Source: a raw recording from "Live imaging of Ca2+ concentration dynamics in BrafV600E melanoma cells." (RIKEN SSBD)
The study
The authors ask what triggers Ca2+ transients in mouse tumour cells, which they use as a proxy for prostaglandin E2 secretion. They film tumours in living mice and cultured melanoma cells.

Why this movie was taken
It is one of a set of 3-min recordings comparing parental and Tbxa2r-knockout cells (no thromboxane A2 receptor) in six dishes, as medium and then receptor agonists were added. These are serum-starved parental BrafV600E mouse melanoma cells expressing GCaMP6s, given 500 nM I-BOP, a thromboxane A2 receptor agonist. Addition time is not recorded (inferred: around the start). Inferred earlier steps in this dish: medium (17 min before), 10 nM (13 min), 100 nM (9 min) and nominal 500 nM I-BOP (4 min); no washout is recorded. How the nominal step differed from this "true" one is not explained. Wide-field, 40x; 19 frames, about 10 s apart, 0 to 180 s; 0.568 µm per pixel. Left: GCaMP6s in grey, brighter when cytosolic Ca2+ rises. Right: dF/F, black (0) through red and yellow to white (1 or more), relative to each pixel's 20th percentile. Field-wide changes were subtracted, so shared changes may be hidden or distorted; movement and focus shifts also appear, and a rise lasting the whole movie does not.

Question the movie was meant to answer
Does cytosolic Ca2+ change in parental cells during this I-BOP step and, if so, when and in which cells?

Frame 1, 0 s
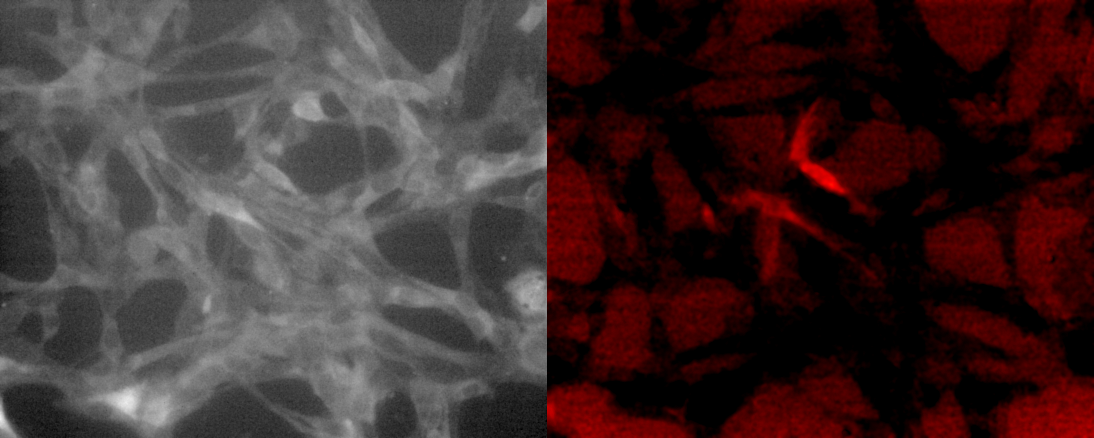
These are BrafV600E mouse melanoma cells, spindle-shaped and overlapping in a meshwork of bundles with cell-free gaps between them. Cytosolic GCaMP6s brightens when it binds Ca2+. In other cells, the thromboxane A2 receptor typically couples through Gq to phospholipase C; the IP3 this makes opens Ca2+ channels in the ER, and pumps then clear the Ca2+, with store-operated entry helping to refill the ER. Raised Ca2+ can also activate cytosolic phospholipase A2, which frees arachidonic acid for prostaglandin synthesis, a plausible reason for using Ca2+ as a proxy for PGE2 secretion. I-BOP tests the receptor arm directly, but these cells have probably met it at lower doses, so some receptors may already be occupied or desensitised.

At this moment Ca2+ is probably elevated in only a few cells: slender ones along the edge of the central gap and others in the adjacent bundle stand above their own baselines in dF/F, while most of the meshwork is near zero. This could be spontaneous activity, residual signalling from earlier doses or an early response. The rounded, bright GCaMP6s cell beside the gap shows little dF/F, so high expression or steadily raised Ca2+ could explain it. The faint dF/F filling cell-free gaps cannot be cellular Ca2+ and probably reflects the field-wide correction.

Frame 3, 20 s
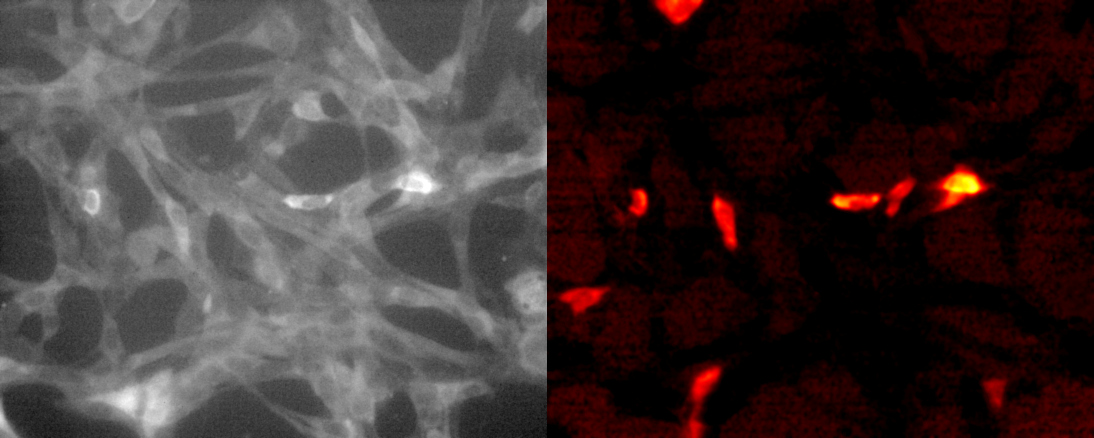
Individual melanoma cells are now firing separate cytosolic Ca2+ transients, probably ER release boosted by Ca2+ entry. By 10 s, GCaMP6s has brightened in about five new cells, most strongly in one on the lower edge of the central gap and also in a slender cell on the edge of the left-hand cluster. By 20 s the gap-edge cell and one at the upper margin remain high, while the other three are back near baseline and about seven more have risen. Onset therefore takes less than 10 s, and some cells clear their Ca2+ about as fast. The cells active at 0 s have also faded. Bright rims around darker centres fit cytosolic sensor largely excluded from the nucleus.

Two cells near the gap-edge cell rise after it, so a local signal such as ATP could pass between them, but distant cells fire too and no wave is visible. Most cells stay quiet. I-BOP could be recruiting cells at different thresholds. Spontaneous firing alone is a weaker explanation: this dish showed no comparable transients during 3 min in medium, and another parental dish given 500 nM I-BOP fired far more widely over the same 10 to 20 s. Lingering earlier agonist could still contribute. Raw GCaMP6s is also brightening across the whole meshwork, by about an eighth relative to the gaps, a shared change that dF/F removes.

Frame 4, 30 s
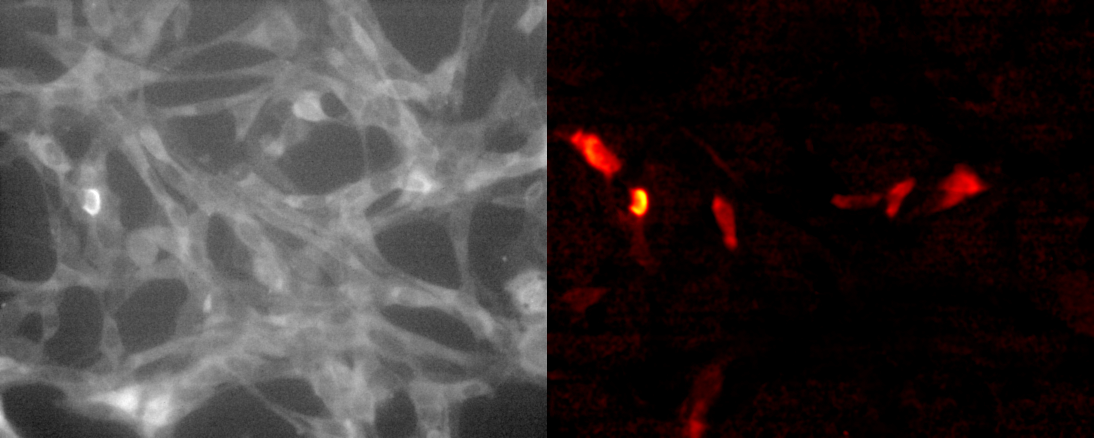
Clearance now outweighs new firing: most of the melanoma cells that were high at 20 s are pumping their cytosolic Ca2+ back down, probably into the ER through SERCA and out across the plasma membrane. The cell at the upper margin is back near baseline, the slender cell on the lower edge of the central gap has lost most of its signal, and the bright cell at the end of that gap has fallen but not recovered. The short cell between these two and a slender cell in the bundle fade more slowly, so transient length varies between cells.

Against this trend, a compact, rounded cell that was already active rises further, and a spindle-shaped cell beside it fires for the first time. Local signalling between them is possible, but one pair could be coincidence. With only about one clear new responder, against about seven in the previous interval, recruitment has slowed. A brief agonist-driven burst fits this timing better than chance clustering of spontaneous transients, since this dish was silent in medium and recruitment in another I-BOP-treated parental dish also peaked by about 20 s. Earlier doses could still contribute.

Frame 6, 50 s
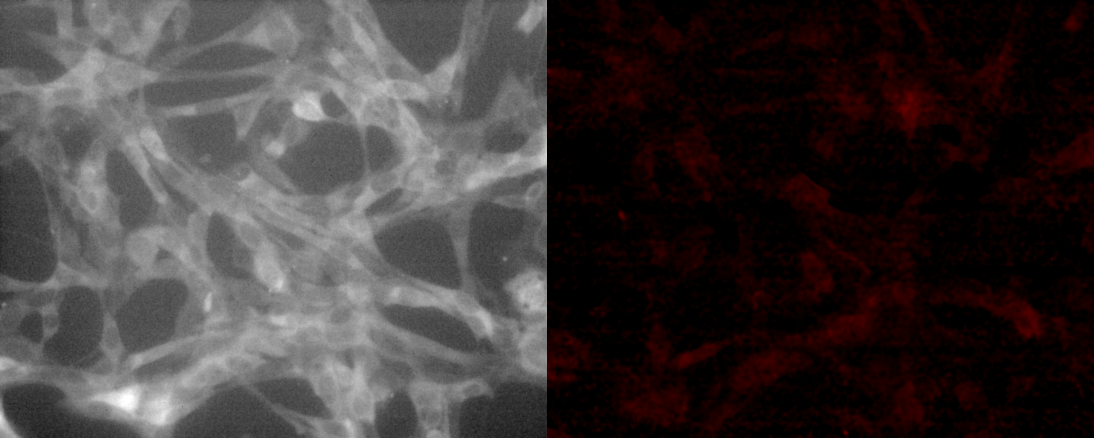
The melanoma cells finish clearing their first round of Ca2+ transients, while a weak rise shared by the meshwork becomes visible. By 40 s the rounded cell and its spindle-shaped neighbour have lost most of their GCaMP6s signal and the cells beside the central gap are at baseline, with no clear new responder; by 50 s the remaining transients are gone. Probably SERCA and plasma-membrane pumps now outpace release.

At 50 s dF/F is instead weakly raised in many previously quiet cells at once, most clearly in a patch above and beside the central gap and along the lower bundle. For most of the meshwork this is probably not an onset at 50 s: raw GCaMP6s in the cells has been climbing relative to the gaps since the first frame, by about 30% in all, and the field-wide correction and each cell's own baseline kept this out of dF/F until now. A shared Ca2+ rise could do this. So could lamp drift, because the gaps brighten too; fine detail does not sharpen, so better focus is a weaker explanation. In medium alone this dish brightened by only about 6% over the same time, so an agonist effect is possible but unproven.

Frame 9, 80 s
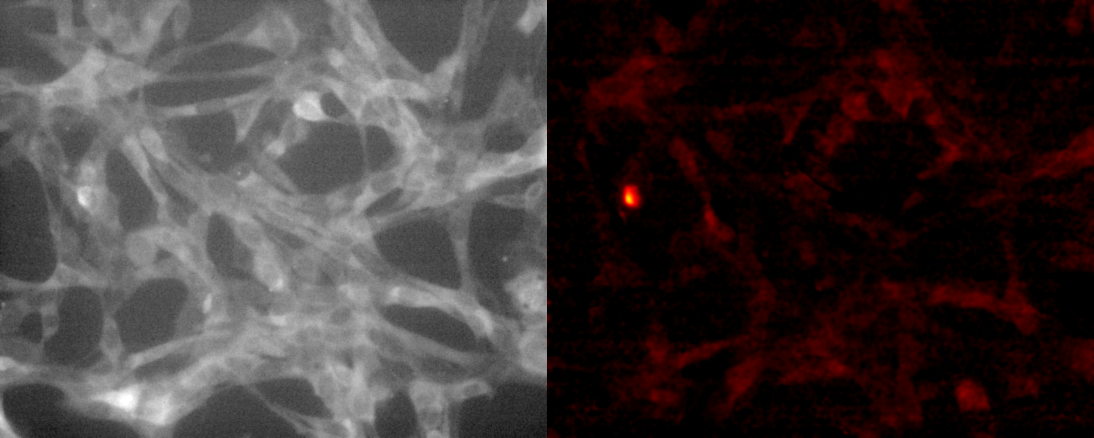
Strong firing stays sparse, and the melanoma cells mostly hold Ca2+ at or slightly above baseline. By 60 s a spindle-shaped cell in the lower bundle rises modestly, then largely fades by 70 s. A compact cell near the lower margin climbs more slowly and is still raised at 80 s. Between 70 and 80 s a small, rounded cell body in the left-hand cluster fires strongly, brightening in raw GCaMP6s too; its neighbours do not follow. It overlaps the edge of the compact cell that fired at 20 to 30 s, but its outline is offset by about 6 µm, so it may be an adjoining cell. These separate timings suggest that each cell reaches its own threshold for ER release.

The weak shared rise persists, so it was not a one-frame flicker, but its pattern shifts: the patch above the central gap fades, then returns with clearer cell outlines, and the upper bundles strengthen by 80 s. Low-level IP3 signalling through occupied receptors could contribute, but a similar faint meshwork signal developed in this dish in medium alone, so it need not involve I-BOP. Overall raw brightness is nearly level over this interval. Neither pattern looks like a strong, synchronous I-BOP response.

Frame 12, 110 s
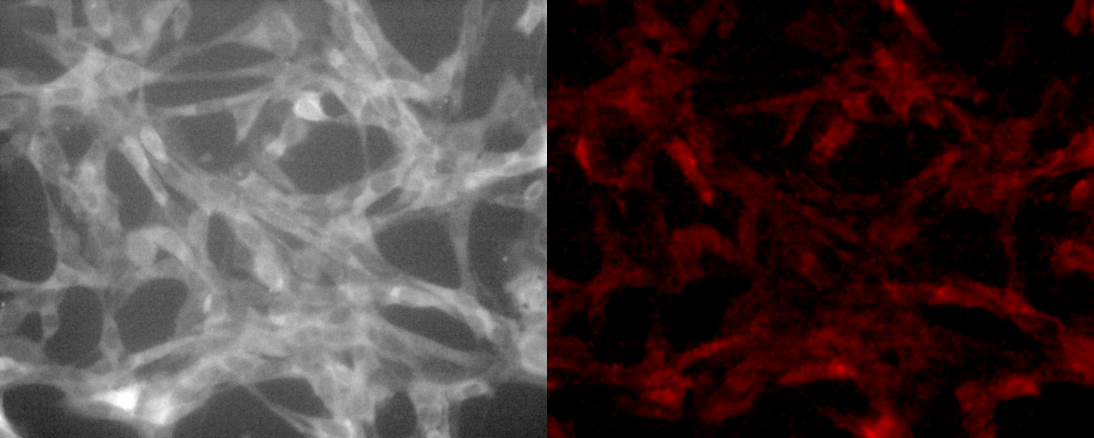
The melanoma cells clear their isolated transients while the weak rise becomes stronger and more widespread. The rounded cell in the left-hand cluster loses more than half of its Ca2+ signal by 90 s and all of it by 100 s, and the compact cell near the lower margin falls to about half by 90 s. Clearance within 10 to 20 s suggests that pumps remain effective.

Meanwhile, the clearest local rise is in the bundle above the lower-right gap, which strengthens by 90 s and then eases. An elongated cell beside the left-hand cluster, a curved cell below it and much of the lower bundle climb over successive frames, without the abrupt onset of earlier firing. A cell at the upper margin rises by 100 s and one at the lower margin by 110 s. Modest, sustained IP3-driven release with Ca2+ entry could do this in individual cells. The part shared by the meshwork is less informative: it follows cell bodies and spares gaps, but a similar gradual rise occurred in this dish in medium alone. Fine detail in raw GCaMP6s does not sharpen, which makes better focus less likely but leaves illumination drift. A delayed or partly desensitised I-BOP response is therefore unproven.

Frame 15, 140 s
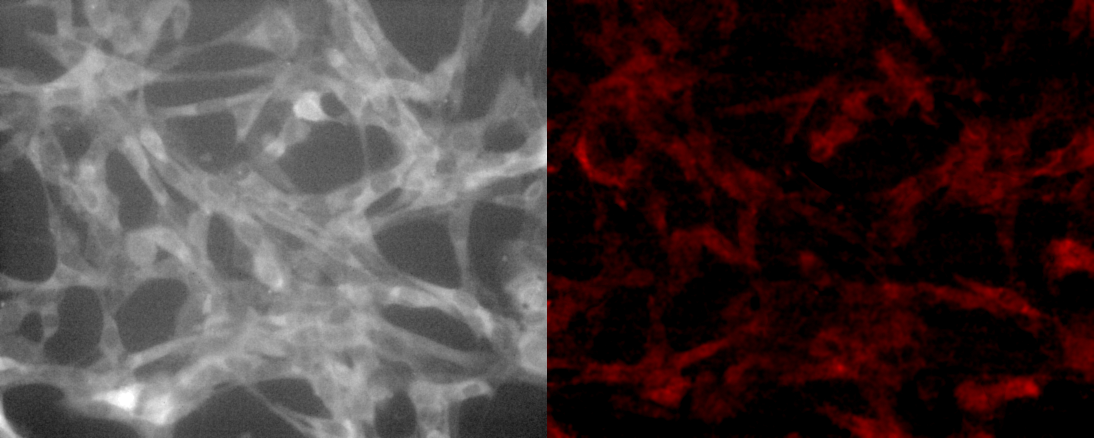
The melanoma cells show no new burst of firing; two cells differ clearly from the shared low signal. A slender, curved cell on the edge of the left-hand cluster climbs from 110 s, peaks at 130 s and has largely fallen by 140 s, while its neighbours do not follow. It brightens in raw GCaMP6s, and its outline largely matches the slender cell that fired there at 10 s, so this is probably one cell firing twice, about 2 min apart. Its slower climb suits gradual IP3-driven release before pumps catch up, and a second transient would mean that its ER had refilled. At the right margin, a cell rises by 120 s and stays raised, so release or entry may be balancing clearance there. The elongated cell by the left-hand cluster and the cell at the lower margin decline from their 110 s levels.

The weak signal shared by the meshwork dips at 120 s, recovers at 130 s and dips again, as raw brightness across cells and gaps changes by about 4%. Similar synchronous flicker occurs in this dish in medium alone and in receptor-knockout cells, so it is probably instrumental rather than Ca2+ signalling. No convincing population-wide I-BOP response appears in this interval.

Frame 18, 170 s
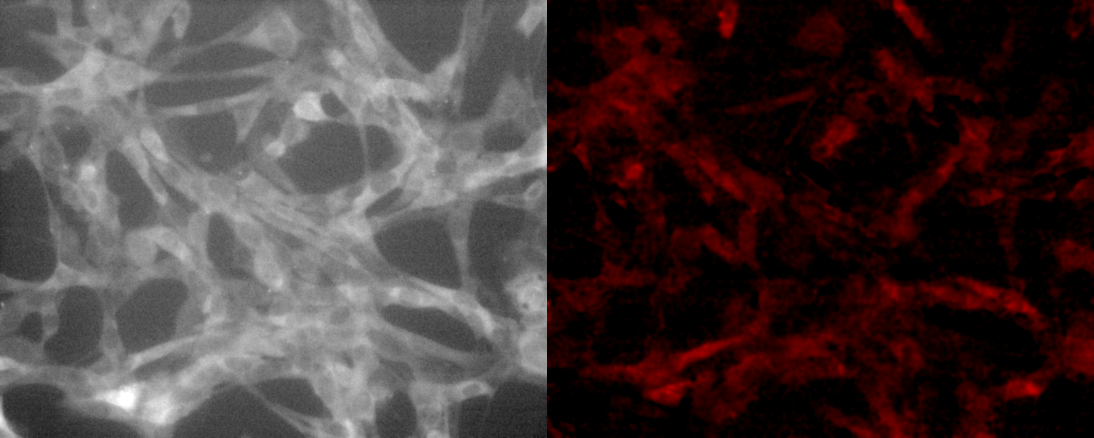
The melanoma cells continue with sparse, weak Ca2+ activity, and clearance differs between cells. The right-margin cell loses GCaMP6s signal gradually from 140 to 170 s, so any balance between Ca2+ supply and removal there was temporary; pumps now probably outpace release and entry. The curved cell beside the left-hand cluster clears faster, finishing its decline by about 150 s. In the lower-right cell, the signal is most extensive around 150 s and then shrinks toward one end, which suggests uneven Ca2+ clearance.

Two small new rises appear apart from each other: a rounded cell body in the left-hand cluster by 160 s, still raised at 170 s, and a compact cell at the upper margin at 170 s. Their separate timing again suits cell-by-cell ER release. The bundle above the lower-right gap stays modestly raised, which could be sustained IP3 signalling or the optical drift shared by the meshwork. Nothing here resembles a coordinated I-BOP response, although prior desensitisation could have blunted one.

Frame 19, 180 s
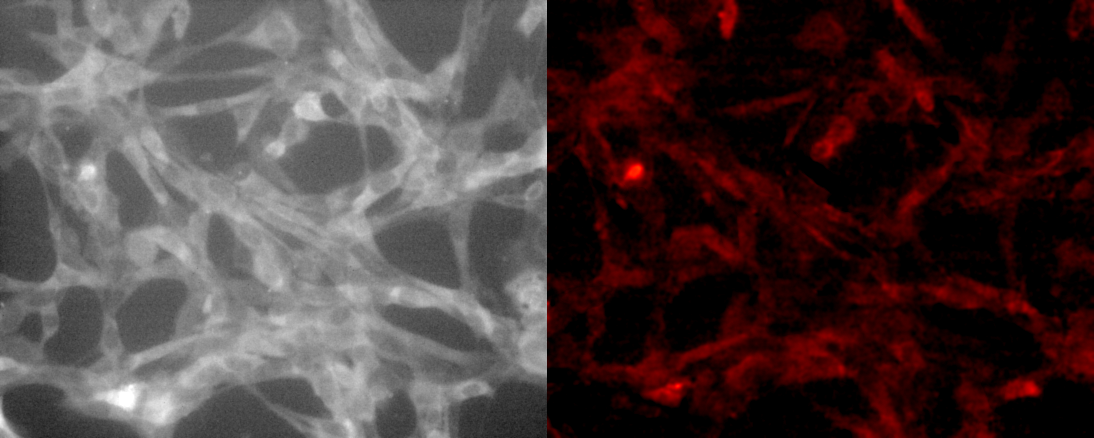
One melanoma cell fires as the recording ends: the rounded cell body in the left-hand cluster, weakly raised since 160 s, brightens sharply between 170 and 180 s in both dF/F and raw GCaMP6s. A slow build-up followed by a steep rise suits IP3 receptors reaching the point where released Ca2+ promotes further release. Its neighbours do not follow, so there is no sign of spread. It lies about 16 µm from the body that fired at 80 s and has a separate outline, so it is probably a different cell. The upper-margin cell rises a little further, while the bundle above the lower-right gap changes no more than the shared flicker.

Over the whole movie, Ca2+ does change in these parental cells, mostly as scattered transients in the first 30 s and then sparse firing. A brief or blunted I-BOP response is plausible: this dish stayed quiet in medium, another parental dish given 500 nM I-BOP responded more widely at the same time, and receptor-knockout cells given lower doses fired only in isolated cells. It is not proven, because the addition time is unknown, earlier doses could leave activity behind, and dF/F removes shared changes.

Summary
In other cells, the thromboxane A2 receptor typically acts through Gq (including when I-BOP is bound, PMC13039517) and phospholipase C, making IP3 that releases ER Ca2+; pumps then clear it, and store-operated entry helps refill the ER. In these melanoma cells, GCaMP6s reports only the resulting cytosolic Ca2+. A few cells near the central gap are raised at 0 s. About five new cells rise by 10 s and about seven more by 20 s, with onsets shorter than 10 s. Clearance dominates at 30 s, and these transients are gone by 50 s. Firing is then sparse: one rounded cell body in the left-hand cluster fires at 80 s, a slender cell there peaks at 130 s, weaker and slower rises come and go between 90 and 170 s, and another rounded cell body in that cluster brightens at 180 s. Raw GCaMP6s in the meshwork also brightens relative to the gaps by about 30% in the first 50 s; dF/F shows only a weak, flickering remnant of shared change from 50 s. No wave spreads between cells.

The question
The movie answers this partly. Cytosolic Ca2+ does change in individual parental cells: mostly between 0 and 30 s, in scattered cells around the central gap, the adjoining bundles, the margins and the left-hand cluster, then in isolated cells, chiefly at 80, 130 and 180 s. The 10, 20, 30, 80, 130 and 180 s frames show this best. Most cells never fire strongly, and I see no strong synchronous response in dF/F.

Other recordings make an I-BOP contribution plausible. The same dish showed no comparable transients during 3 min in medium. Another parental dish given 500 nM I-BOP responded with the same timing but over about five times more of the field (15% against 3% in the first 50 s). In two receptor-knockout dishes given lower doses, only isolated cells fired. Spontaneous transients do occur in parental cells before any addition, but there they were spread through the recording. Cause is still not proven: the addition time is unknown, cells were already active at 0 s, and earlier doses may have left activity behind or desensitised receptors, as a thromboxane mimetic does to the human receptor (PMC2680961). Field-wide subtraction could also hide a shared response or one sustained throughout.

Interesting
1. The left-hand cluster is active at 10, 20 to 30, 80, 130 and 180 s. The slender cell active at 10 and 130 s is probably the same one, firing twice. The rounded bodies are probably different cells: the 80 s body overlaps the edge of the 30 s cell about 6 µm away, and the 180 s body lies about 16 µm from the 80 s one. Local ATP or shared excitability could explain the clustering. Confidence is moderate for the repeat and low for local signalling; test with longer tracking, apyrase and P2 receptor blockers.

2. Clearance differs between cells: some recover within 10 s, while the right-margin cell takes over 30 s. Pump capacity or Ca2+ entry may vary. I am fairly confident of the difference, not its cause. Test with faster imaging, partial SERCA inhibition and Ca2+-free medium.

3. Cell-free gaps exceed cells in dF/F at 0 s, and cells exceed gaps later, because the cells brighten more than the correction allows for. The 30% rise in the first 50 s compares with about 6% in this dish in medium, so a slow shared Ca2+ rise could contribute. Lamp drift could do the same, since gaps brighten too; better focus is less likely, since fine detail does not sharpen. The later weak signal and its synchronous flicker say little about I-BOP, because both also appear in medium alone. Confidence is low; test with a ratiometric or Ca2+-insensitive reference, vehicle controls and a receptor antagonist.

